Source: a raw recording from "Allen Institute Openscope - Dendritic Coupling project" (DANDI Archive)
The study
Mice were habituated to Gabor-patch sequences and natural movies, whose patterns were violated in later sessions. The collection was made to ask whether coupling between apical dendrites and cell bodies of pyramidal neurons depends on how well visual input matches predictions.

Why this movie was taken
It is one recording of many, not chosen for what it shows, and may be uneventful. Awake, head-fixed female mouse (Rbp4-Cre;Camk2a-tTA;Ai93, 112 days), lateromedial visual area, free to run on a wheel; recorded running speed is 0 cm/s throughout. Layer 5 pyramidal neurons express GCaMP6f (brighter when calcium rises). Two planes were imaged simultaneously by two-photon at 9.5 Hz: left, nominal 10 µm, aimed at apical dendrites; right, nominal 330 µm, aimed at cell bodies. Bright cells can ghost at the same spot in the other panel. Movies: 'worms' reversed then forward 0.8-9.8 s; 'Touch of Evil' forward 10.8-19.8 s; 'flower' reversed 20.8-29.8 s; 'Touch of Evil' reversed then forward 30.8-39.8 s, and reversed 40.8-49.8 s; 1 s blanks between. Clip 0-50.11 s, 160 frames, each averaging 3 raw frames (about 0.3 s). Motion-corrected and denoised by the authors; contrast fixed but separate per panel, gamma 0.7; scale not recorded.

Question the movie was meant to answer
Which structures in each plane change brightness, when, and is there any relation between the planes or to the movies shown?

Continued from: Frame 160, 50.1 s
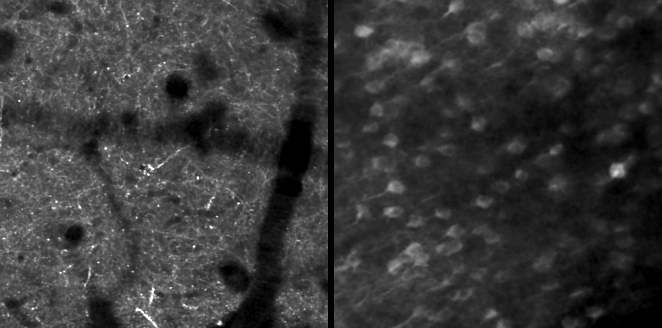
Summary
Layer 5 pyramidal neurons combine input near the soma with input to a superficial apical tuft; spikes in either compartment can admit calcium and influence the other. In this stationary mouse, sparse somata took turns firing. Most signals lasted about a second or less, but one neuron stayed active at 10.7-14.8 s, probably through repeated spiking. Activity clustered at 7.2-7.6 s and most strongly at 34.0-34.4 and 43.8 s, and nearly ceased at 38.8-39.1 s while a movie still played. Tuft branches lit up more briefly, at 5.4, 7.6, 10.1, 15.1, 18.0, 22.1, 29.0, 31.5-33.7, 34.4-35.6, 41.6-43.2, 49.5 and 50.1 s, probably through regenerative or back-propagated spikes. Some were repeats: one branched dendrite lit at 18.0, 33.1 and 42.9 s, and one edge branch at 7.6, 9.5 (weakly) and 15.1 s, each time with the same soma. Other somatic bursts had no visible tuft partner. Spikes and synaptic input were inferred from calcium, not recorded.

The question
Partly answered. The movie clearly shows which structures changed and when: individual somata, with some proximal dendrites, in the deep plane, and discrete branches in the superficial plane. Most overlaps prove little, because some soma was switching on within a frame of about 86% of moments. The repeated pair of edge branch and crowded-group soma is stronger evidence: all three events matched, at positions excluding simple ghosting. The branched dendrite shared two of its three events with one corner soma. Both suggest coupling without proving that a pair is one neuron. The burst at 43.8 s had no extended tuft partner; in primary visual cortex about 40% of layer 5 somatic events fail to reach the tuft, while nearly all tuft events have a somatic counterpart (PMC6974354), so unpaired somata are expected and unpaired tufts probably have owners out of view. Relation to the movies is unresolved: deep activity was higher in the two seconds after each blank than during it, but there were only four blanks, another animal's recording did not show this consistently, and activity also arose during blanks and mid-movie. Single presentations cannot separate visual responses, or effects of altered movies, from chance.

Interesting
1. Proximal dendrites dimmed before their own soma at 44.1-44.4 s: they fell to about a third while an unsaturated part of the soma fell to half. Larger surface relative to volume may speed clearance. Moderately sure; the brightest somatic parts were saturated. Test: fit decay rates in unsaturated raw data.

2. A superficial edge branch and one soma in a crowded group brightened together at 7.6, 9.5 and 15.1 s, and neither had an unmatched event; the branches faded sooner. They may be one neuron's tuft and cell body. Moderate confidence, since three events are few and shared input could mimic this. Test: trace the branch down a z-stack and correlate both across the session.

3. Nearly synchronous activity, as at 34.0-34.4 and 43.8 s, arose without running, and the overall brightness of both planes rose and fell together throughout. Arousal or shared input might recruit these cells and the surrounding neuropil. Low confidence, because chance, small focus shifts or signal shared between planes are possible; other recordings show the same shared brightness. Test: compare cluster frequency with time-shifted traces, add pupil recordings and repeat the movies.

